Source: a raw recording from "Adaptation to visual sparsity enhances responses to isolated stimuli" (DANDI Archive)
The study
The authors image genetically targeted neurons of the motion-vision pathways in the optic lobe of living, head-fixed Drosophila viewing light and dark patterns. They ask whether and how these neurons adapt to stimulus sparsity, that is, whether contrast changes are rare and isolated or dense.

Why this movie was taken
It is one of many recordings in the collection, not picked for what it shows, so it may be uneventful. A female fly, 2-7 days old, expresses iGluSnFR in Mi1 cells of the ON pathway (R19F01 driver); brighter means more glutamate reaching the cells. Neighbouring optic-lobe columns serve neighbouring points of the visual field. Top panel: fluorescence in one optical plane. Bottom panel: difference from each pixel's median over the clip (grey none, white brighter, black dimmer). The clip is the first minute of 15 min: 156 frames, each averaging 5 raw frames, about 0.38 s apart at the stated 13 frames/s (the file also lists 3), so faster changes are blurred. Which stimuli were shown, and when, is not recorded; scale is unknown. Images are smoothed, and bleaching is uncorrected. Speckle is photon noise; paired black and white edges may be tissue motion; faint stripes may be stray stimulus light.

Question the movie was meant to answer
Does the glutamate signal at Mi1 cells change during visual stimulation, and if so where, when and in which direction?

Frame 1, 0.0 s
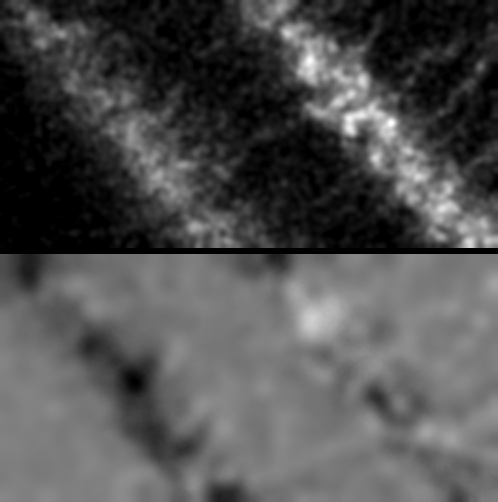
The arbors of many Mi1 neurons, lined up side by side in the fly's medulla, form two bands that are two synaptic layers. Each Mi1 serves one column, so distance along a band corresponds to position in the visual field. Thin neurites run between the bands and on past the stronger one, with only very faint fibres beyond the weaker one, so the weaker layer is probably M1, the outermost, and the stronger one M5; this is a guess from shape.

From other work, Mi1 receives glutamate in M1 and M5 with L1's polarity: the iGluSnFR signal there falls when light comes on and rises when it goes off, whereas the weak M9/10 signal rises to both (PMC6845231). Mi1 itself is excited by light, so a dimming can accompany excitation. The glutamate-gated chloride channel GluClα takes part in this sign inversion, but removing it from Mi1 alone leaves ON responses intact, and GABA receptors contribute too (same paper). The experiment asks how this input follows, and perhaps adapts to, sparse or dense contrast changes.

At this moment the weaker layer receives less glutamate than its typical level, by about a fifth along much of its length. The stronger layer is mixed, with one patch raised and smaller ones lowered. This layer is also low in the first frame from other flies in the study, so the dip probably belongs to the start of the recording, perhaps the display coming on, rather than to tissue displacement.

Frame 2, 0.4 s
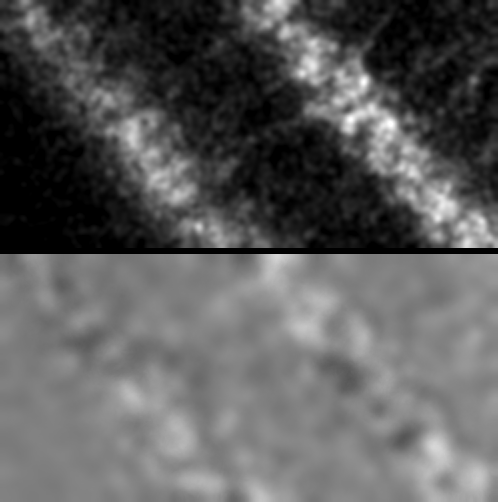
Glutamate reaching the weaker Mi1 layer recovers within one frame. The dimming along the band is gone, and its middle and lower stretches now sit about 5-10% above their typical level, while columns further up stay slightly low. iGluSnFR follows glutamate within tens of milliseconds in other work, so a real rise could easily fit in 0.38 s. If L1 supplies it, L1 terminals in these columns probably depolarized, as after local darkening or as a light response decayed, which would return inhibition to Mi1.

The stronger layer does not follow as a unit: both of its ends gain signal, its earlier raised patch persists, and small patches between stay low. Such unevenness could reflect columns viewing different contrasts. The arbors have barely shifted between the two frames, so movement explains the rebound poorly, but one rebound at the start of a recording cannot be assigned to a visual stimulus.

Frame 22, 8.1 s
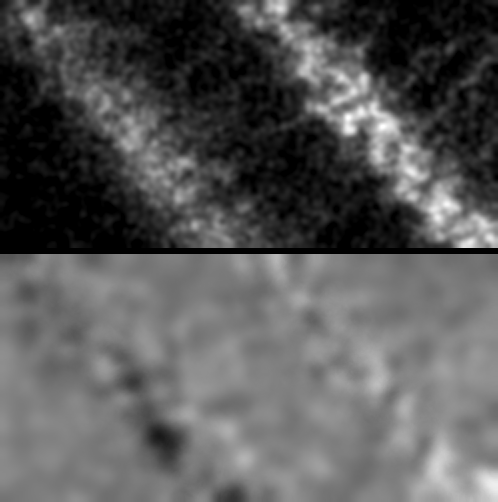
Glutamate reaching the weaker Mi1 layer has begun to swing down and up about every 2 s. After some 3 s near its typical level, the layer's lower columns lose about a fifth of their signal at 4.2 s, again at 6.2 s, and about a tenth at 8.1 s; between these dips the layer rises above typical, most at 5.0 and 7.3 s, when the upper columns gain about 20%. If L1 supplies this glutamate, its terminals probably hyperpolarize in each dip and depolarize in each rise, as they would to light and dark alternating over a wide part of the visual field, so that Mi1 is relieved of inhibition and inhibited in turn.

The upper columns dip only about half as much. The far lower end of the stronger layer does the opposite, brightening by 13-19% at each dip, so the columns there may see the reverse contrast, or that layer may draw on other glutamate sources. The layers hardly shift during these swings. The same layer dips within a frame or two of these times in four other flies from the study, so a shared visual program drives it better than movement of this brain does.

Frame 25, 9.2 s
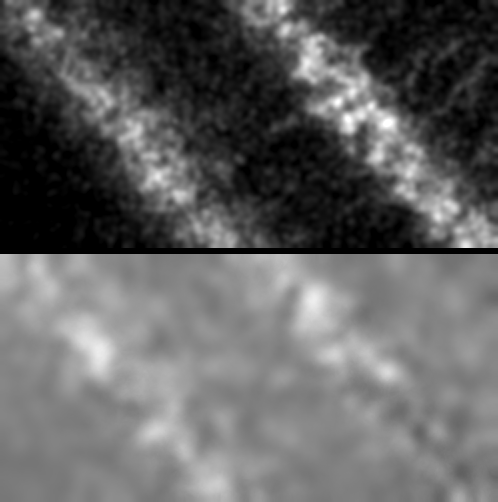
Glutamate returns to the weaker Mi1 layer, completing another cycle of its 2 s rhythm about a second after the dip. Its upper columns are already about 13% above their typical level at 8.5 s, while the lower stretch stays dim until 8.8 s; by 9.2 s the whole layer is raised by 13-19%. If L1 supplies this input, its terminals probably depolarized again, as they would when the field darkens, restoring inhibition to these Mi1 cells, the upper columns slightly ahead of the lower ones.

The stronger layer's upper-to-middle part also gains signal from 8.5 s, up to about 13% at 9.2 s, while its far lower end loses its earlier excess. Part of the stronger layer therefore shares the rise, though it rose while the other layer's lower stretch was still low, so the two are not locked together. The arbors keep their positions, and the weaker layer brightens at 9.2 s in three other flies too, which fits a common stimulus rather than a change of focus.

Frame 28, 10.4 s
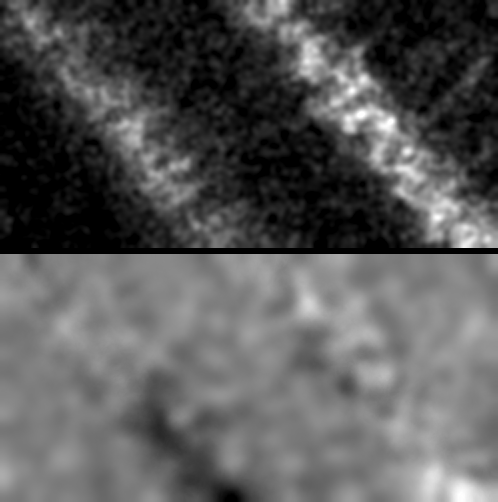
Glutamate reaching the weaker Mi1 layer falls again in its middle-to-lower stretch, the fourth dip since 4 s and about 2 s after the last. The upper columns lose their excess by 9.6 s, while the lower ones stay slightly raised until then; the loss, about a fifth of the signal, appears within a frame at 10.4 s and only in the lower columns. If L1 supplies this glutamate, its terminals there probably hyperpolarized, as brightening of that part of the field would cause, relieving these Mi1 cells of inhibition.

The stronger layer's far lower end rises by 15-18% at 10.0-10.4 s, slightly before the other layer's loss, so the opposite swings recur together but not quite in step. Slight paired edges in both layers at 10.0-10.4 s suggest small displacements, but these are far smaller than the bands are wide and too small to account for the dip, which coincides with one in other flies.

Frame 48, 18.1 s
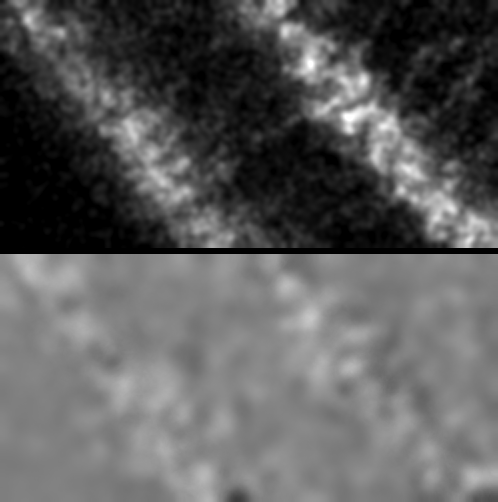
Glutamate reaching the weaker Mi1 layer keeps alternating about every 2 s. Its lower columns dip at 12.3 s, the strongest of these at about 21%, at 14.2-15.0 s and at 16.5-16.9 s; in between, the layer rises at 11.2, 13.1-13.8, 15.4 and 17.3 s, its upper columns by 15-22%. By 18.1 s the layer is mildly raised. Upper columns dip only briefly at 12.3 and 14.2 s and return to rise while the lower ones are still low. If L1 supplies this glutamate, its terminals probably hyperpolarize and depolarize in turn as light and dark alternate over much of the field, releasing and restoring inhibition of Mi1.

The stronger layer's far lower end again rises by about 13% during the 12.3 and 16.5 s dips, the opposite phase, while its upper part rises a little with the other layer. The even spacing and the same timing in four other flies make a repeated visual stimulus the best explanation. The dips shrink and grow without a clear trend, and half-second changes are blurred by the frame rate, so they show no adaptation.

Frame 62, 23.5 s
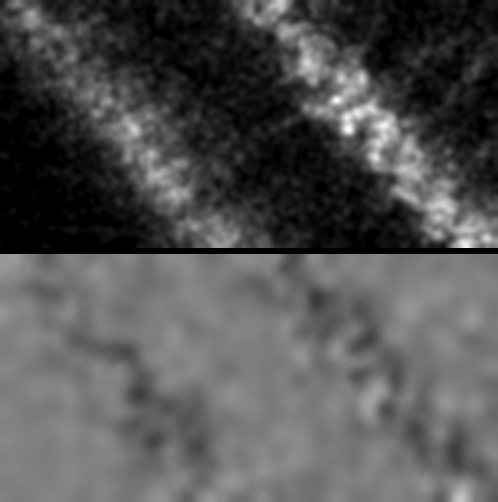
The weaker Mi1 layer's 2 s rhythm of glutamate input has stopped, and both layers drift slowly downward instead. After the last rise near 17.3 s no further swing of that size appears: the weaker layer stays within a few percent of typical to about 21 s and is only 7-8% low along its whole length at 23.5 s. The stronger layer falls from above typical before 18 s to 7-10% below it by 22-23 s in its upper part. The end of the rhythm, shared by other flies from the study at the same time, probably marks a change of stimulus to a steady field.

If L1 supplies both layers, its terminals may settle to a lower mean release once the flashes end. Bleaching could add to this drift, because the stronger layer's early signal does sit above its typical level for the minute. Small losses at 22.7 and 23.5 s lie near the noise, with slight paired edges that suggest a little displacement, so they are weak evidence for separate responses.

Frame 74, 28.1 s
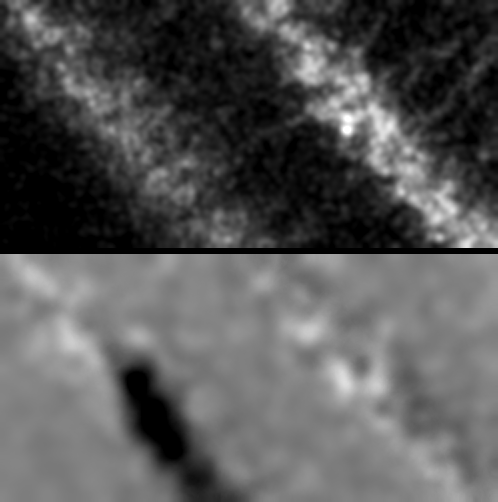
Glutamate reaching the weaker Mi1 layer falls in a wave that passes from the upper columns to the lower ones. A milder loss, greatest in the upper columns, comes at 25.8 s and partly recovers. The wave then starts at 27.3 s at the upper end, includes most of the layer at 27.7 s, and by 28.1 s has left the upper columns about 12% above typical while the lower ones are down by about a third, the deepest loss so far. If L1 supplies this input, a bright edge or bar crossing the visual field would hyperpolarize its terminals in this order, relieving each Mi1 of inhibition in turn; the upper columns' rebound suits darkening behind it.

The stronger layer does not share the loss and is raised by only a few percent, so one common drive to both layers is doubtful. Slight paired edges suggest a small shift, but the lower arbors' loss is not regained on either flank and the stronger layer keeps its texture. Three other flies show a loss passing the same way within about half a second of this one, so movement is a poor explanation.

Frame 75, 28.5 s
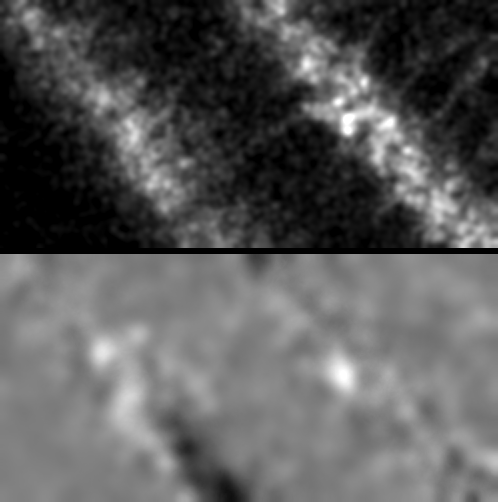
Glutamate signal returns within one frame to the middle columns of the weaker Mi1 layer, now about 15% above their typical level, while the loss lingers only at the lower end, where it is about 19%. The wave has therefore run from upper to lower columns in about a second, and each stretch overshoots as it recovers. If L1 supplies this input, its terminals hyperpolarize and then depolarize in turn, as a bright bar or edge followed by darkening would make them, first relieving and then inhibiting each Mi1.

Along the lower stretch the layer is pale on its outer edge and dark on the side facing the stronger layer, which suggests slight displacement, but the layers have shifted far less than their width and the stronger one keeps its texture. In another fly from the study the upper columns also brighten sharply at this moment while the lower ones are still dim, so the sequence probably belongs to the stimulus.

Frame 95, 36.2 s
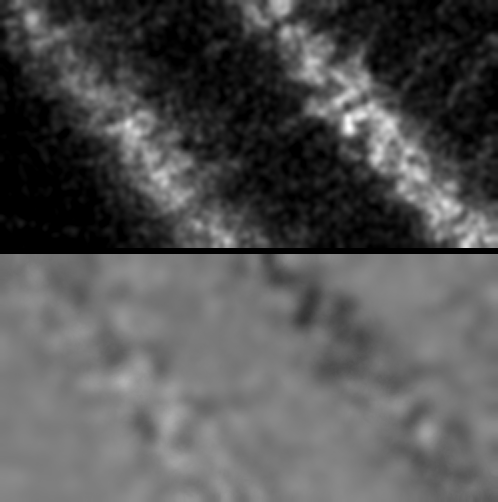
Glutamate reaching the stronger Mi1 layer now declines while the weaker layer holds its input. The weaker layer's lower end recovers and overshoots by 28.8 s, and its lower columns are raised by about 10% near 32 s before easing to typical by 36.2 s. The stronger layer's upper part rises by about 8% at 29.2 s, soon after the wave has crossed the other layer, then falls below typical from 33.8 s and is about 10% low by 36.2 s.

This fall over several seconds is slower than the waves and flashes before it. If L1 supplies this layer, its terminals probably released less glutamate on average, relieving Mi1 of inhibition; adaptation is conceivable but untestable without the stimulus record. The weaker layer's hold argues against one drive shared by both. The arbors do not shift appreciably, and bleaching could contribute, showing most in the brighter layer.

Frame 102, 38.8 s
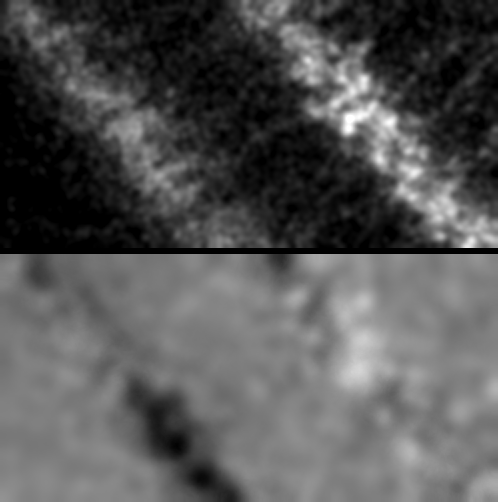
Glutamate reaching the weaker Mi1 layer falls again in its lower columns, by about a quarter. The stretch is near typical until 37.7 s; at 38.1 s its lower part loses about 18%, the loss spreads to the middle columns at 38.5 s, and at 38.8 s it is deepest at the lower end. If L1 supplies this input, its terminals there probably hyperpolarized over about a second, as when a bright edge enters the lower part of the field, relieving Mi1 of inhibition.

The stronger layer's upper part stays about 9% low until 38.5 s, then rises to or above typical within one frame as the other layer's loss deepens, so bleaching cannot be the main cause of its slow decline. Opposite changes do not fit one shared L1 drive, though other glutamatergic medulla neurons could contribute.

The loss has no matching pale flanks, and the two layers keep their positions. The same layer is low at this time in three other flies from the study, so a visual stimulus explains it better than tilt.

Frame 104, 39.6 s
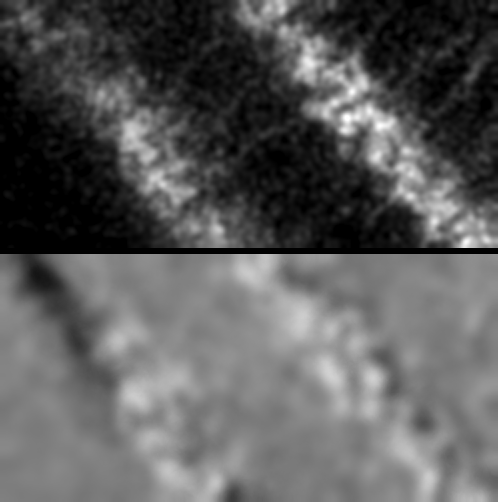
Glutamate loss now moves up the weaker Mi1 layer. At 39.2 s the middle columns are down by 30-38% while the lower end has already recovered; by 39.6 s the middle and lower columns slightly exceed typical and the upper ones are down by about a quarter. If L1 supplies this input, its terminals hyperpolarize and then depolarize in turn along the map, relieving each Mi1 of inhibition briefly, as a bright edge or bar moving across the visual field would do.

The stronger layer is raised by about 8-10% in its upper part through both frames, without a wave of loss. At 39.6 s pale inner and dark outer edges mark both layers, so the tissue is slightly displaced, but by far less than the width of a band, and at 39.2 s the arbors' loss is not regained on their flanks. In three other flies the upper columns brighten at 39.2-39.6 s after being low, so this sequence fits a shared stimulus better than movement of this brain. The blur of the dimmed arbors is what weak, noisy fluorescence would also produce.

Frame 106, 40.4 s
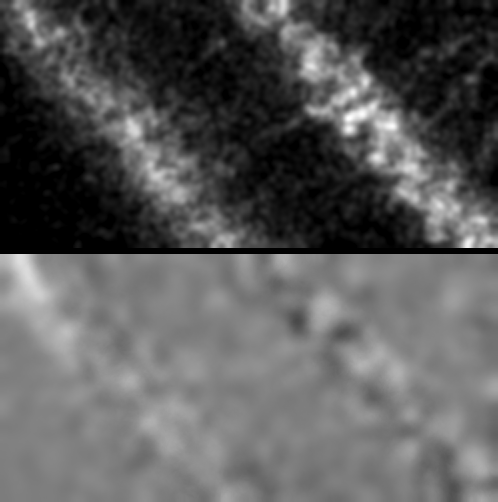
Glutamate signal returns to the weaker Mi1 layer's upper columns, ending the wave that began near its lower end. These columns, about a quarter down at 39.6 s, are 10-17% above typical with the middle ones at 40.0 s; by 40.4 s only the uppermost stay clearly raised and the rest is near typical. The loss therefore passed from lower to middle to upper columns in about a second, each stretch overshooting as it recovered. If L1 supplies this input, a bright edge or bar moving across the visual field would hyperpolarize its terminals in that order, relieving each Mi1 of inhibition in turn, and the darkening behind it would account for the overshoot.

At 40.4 s the stronger layer has dark patches on its inner side and pale ones outward, reversing the 39.6 s pattern, so the tissue settles back slightly. That shift is small, and a similar rebound in other flies from the study at about this time supports a visual cause for the wave.

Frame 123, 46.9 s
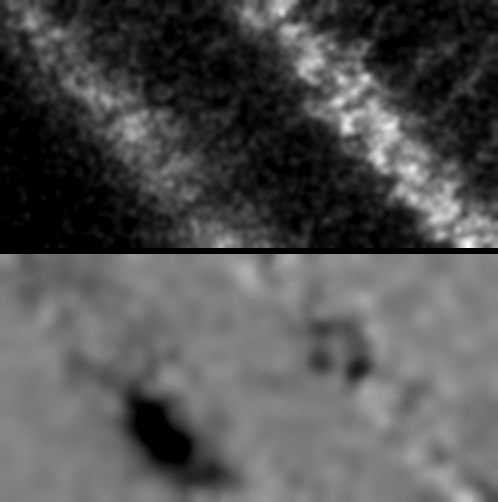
Glutamate reaching the weaker Mi1 layer falls again in its middle-to-lower columns, by up to about 40%, slightly deeper than any loss before. Until 45.8 s that stretch stays within a few percent of typical, apart from a mild rise near 42-43.5 s; the loss starts at the lower end at 46.5 s and extends to the middle at 46.9 s, while columns further up dim by less than a tenth. If L1 supplies this input, its terminals there probably hyperpolarized strongly, as to local brightening, relieving those Mi1 cells of inhibition.

The stronger layer's upper-to-middle part, patchily low since about 43.8 s, stays so instead of rising as at 38.8 s, so opposite changes in the two layers are not a fixed rule.

The arbors keep their positions, the stronger layer stays crisp and pale flanks are slight. Three other flies lose signal in this layer's lower columns at 46.5-47.3 s, so a stimulus is the best explanation, and blur in the dimmed arbors mostly reflects their weak signal.

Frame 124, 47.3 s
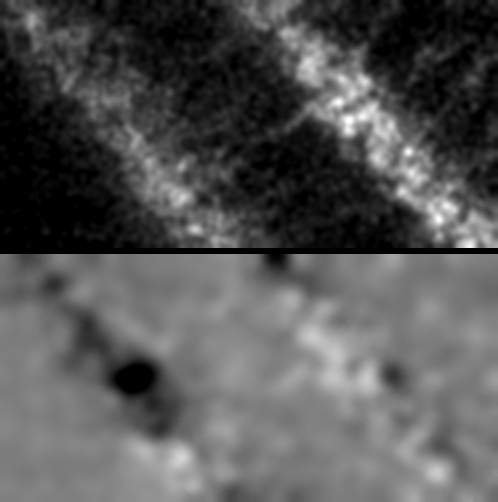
Glutamate signal returns to the weaker Mi1 layer's lowest columns, now slightly above typical, while the deepest loss, about 30%, has moved to the middle columns and a loss of about 20% extends into the upper ones. This repeats the lower-to-middle-to-upper order seen near 39-40 s. If L1 supplies this input, a bright edge or bar crossing the visual field would hyperpolarize its terminals in turn, briefly relieving each Mi1 of inhibition. Meanwhile, the stronger layer's middle part rises by about 8% within one frame and its upper tip dims, with no wave of its own.

Both layers have shifted together a little along the medulla, more than in most frames but still far less than a column group's extent, and such a shift would not dim one layer alone. In another fly from the study the upper columns already brighten at this moment after the lower ones dimmed, so the order probably reflects a moving stimulus, reaching each fly's columns at slightly different times.

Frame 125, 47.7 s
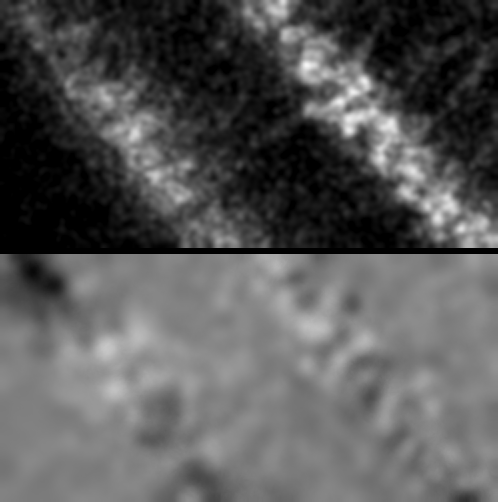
Glutamate signal returns to the weaker Mi1 layer's middle columns, while the deepest loss moves on to its uppermost ones. The middle columns, about 30% down at 47.3 s, are now 8-15% above typical, the upper ones are down by a quarter to a third, and a small residue remains below the middle. The loss thus passes from lower to middle to upper columns in about 1.2 s, in the order and at roughly the pace seen at 38.8-39.6 s. If L1 supplies this input, an edge or bar sweeping the visual field would hyperpolarize its terminals in turn, relieving each Mi1 of inhibition, and its dark side would raise glutamate behind it.

The stronger layer shows fine alternating pale and dark patches, as slightly displaced arbors would, rather than a sequential loss of its own. That displacement is too small to explain the wave, and the matching order at this time in other flies favours a visual response over a brain movement.

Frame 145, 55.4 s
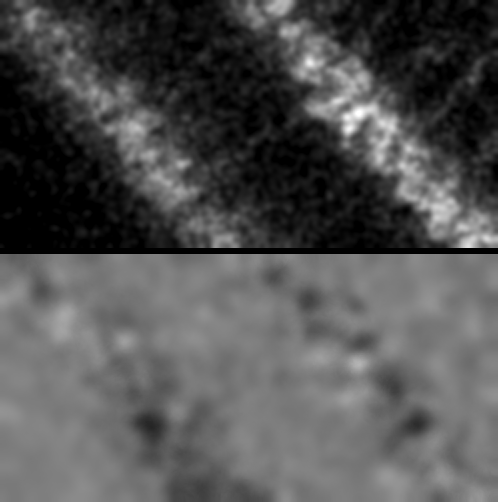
Glutamate reaching the weaker Mi1 layer overshoots where the wave ended, then rises and falls more slowly in the middle-to-lower columns. The upper columns jump to over 20% above typical at 48.1 s and are near it by 48.8 s, while the lower ones recover from a mild loss. The lower end is raised at 50.4 s, the middle-to-lower stretch is 12-15% above typical at 51.2-51.5 s and still about 10% at 53.1 s, and it is back to typical by 54.2 s. At 55.4 s the lower columns are about 15% low. If L1 supplies this input, its terminals probably depolarized, as to local darkening, strengthening inhibition of Mi1, then hyperpolarized and relieved it.

The rise has almost no dark flanks and the arbors keep their positions, so it is probably real glutamate. Other flies from the study show slow rises in this layer around 49-51 s, though not at quite the same time. The stronger layer rises by only a few percent near 52-53 s, and at 55.4 s loses signal in scattered patches, to which bleaching could add.

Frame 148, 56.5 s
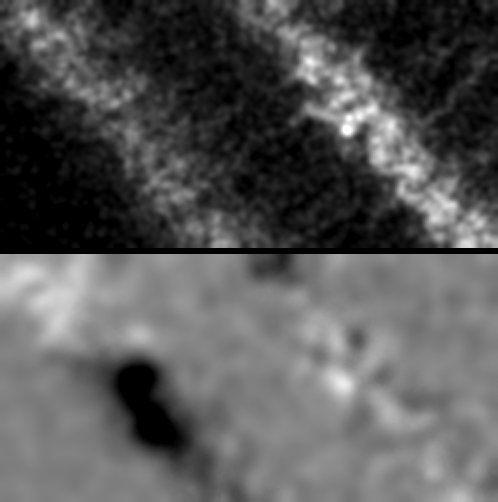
Glutamate loss passes down the weaker Mi1 layer. The upper tip loses about 30% of its signal at 55.8-56.2 s, while a milder loss runs along the rest of the layer; by 56.5 s the upper columns exceed typical by over 20% and the middle ones are down by about 40%, among the deepest losses so far. The lower end is only about 12% low. If L1 supplies this input, its terminals in the middle columns probably hyperpolarized within a frame, relieving Mi1 of inhibition, as upper ones depolarized.

The strongest loss thus moves from upper to middle columns, opposite to the waves near 39 and 47 s but the same way as at 27.3-28.1 s. An edge or bar moving the other way across the field would do this. The arbors barely shift, and the stronger layer is slightly raised and crisp. Other flies from the study show a loss and rebound in this layer at about this time, so movement is a poor explanation.

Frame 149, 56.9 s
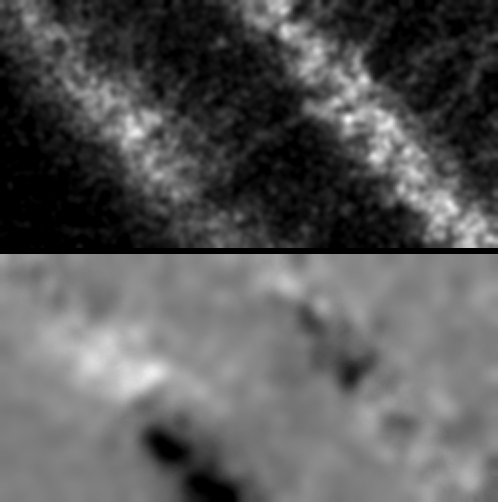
Glutamate signal returns to the weaker Mi1 layer's middle columns, which now exceed their typical level by up to about 27%, while the deepest loss, over 30%, moves on to its lower ones. The upper columns lose their excess and settle near typical. Since 55.8 s the loss has passed from upper to middle to lower columns in about a second, each stretch overshooting as it recovers, in the direction taken at 27.3-28.5 s and opposite to that at 39 and 47 s. If L1 supplies this input, an edge or bar crossing the visual field would hyperpolarize its terminals in turn, relieving each Mi1 of inhibition, and darkness behind it would raise glutamate again.

The stronger layer regains its upper tip but turns low in mid-length patches, without a matching wave. The layers hold their positions, so tilt explains the sequence poorly; in another fly from the study the upper columns are bright and the lower ones dark at this same moment, as a shared moving stimulus would produce.

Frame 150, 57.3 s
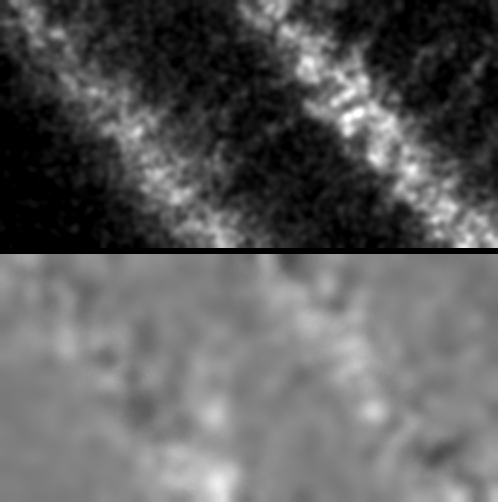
Glutamate signal returns to the weaker Mi1 layer's lower columns, completing the downward wave. The stretch that was over 30% down at 56.9 s now exceeds its typical level, by about 24% at the lower end, while the middle columns give up their overshoot and settle near typical. If L1 supplies this input, its terminals in the lower columns probably depolarized within a frame, restoring inhibition of those Mi1 cells last.

The stronger layer also reverses: its upper-to-middle part, patchily low at 56.9 s, is now raised by about 8%. A slight outer-dark, inner-pale pairing in the weaker layer's middle suggests a little displacement, too small to cause the recovery; the lower columns also brighten at this moment in another fly from the study. The deepest losses, near 28, 39, 47 and 56 s, recur every 8-11 s and run in either direction, which suits moving edges or bars presented one at a time.

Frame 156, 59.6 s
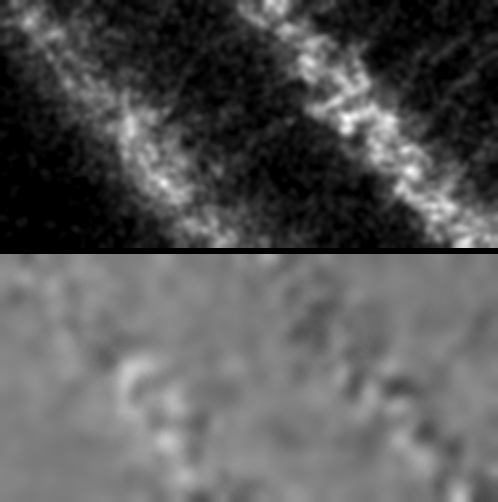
Glutamate reaching the weaker Mi1 layer stays raised for over a second after the wave, then subsides. The excess spreads from the lower end into the middle columns by 57.7 s, reaches the whole layer at 10-18% from 58.1 to 58.8 s, and is only a few percent by 59.2-59.6 s. If L1 supplies this input, its terminals probably depolarized, as to local darkening or after a light response, strengthening inhibition of Mi1. The rise outlasts the one-frame overshoots and has few dark flanks, like that at 51.5 s, so it is probably real glutamate, although better focus is not excluded.

The stronger layer instead goes from mildly raised to slightly low by 59.6 s, again without a common time course. At 59.6 s both layers are paler toward the same side, as after a small common shift. The minute therefore shows glutamate input to Mi1, mainly in the weaker layer, following events shared with other flies and so almost certainly visual: alternations every 2 s, then waves in either direction. Without the stimulus record, contrast sign and adaptation cannot be judged.

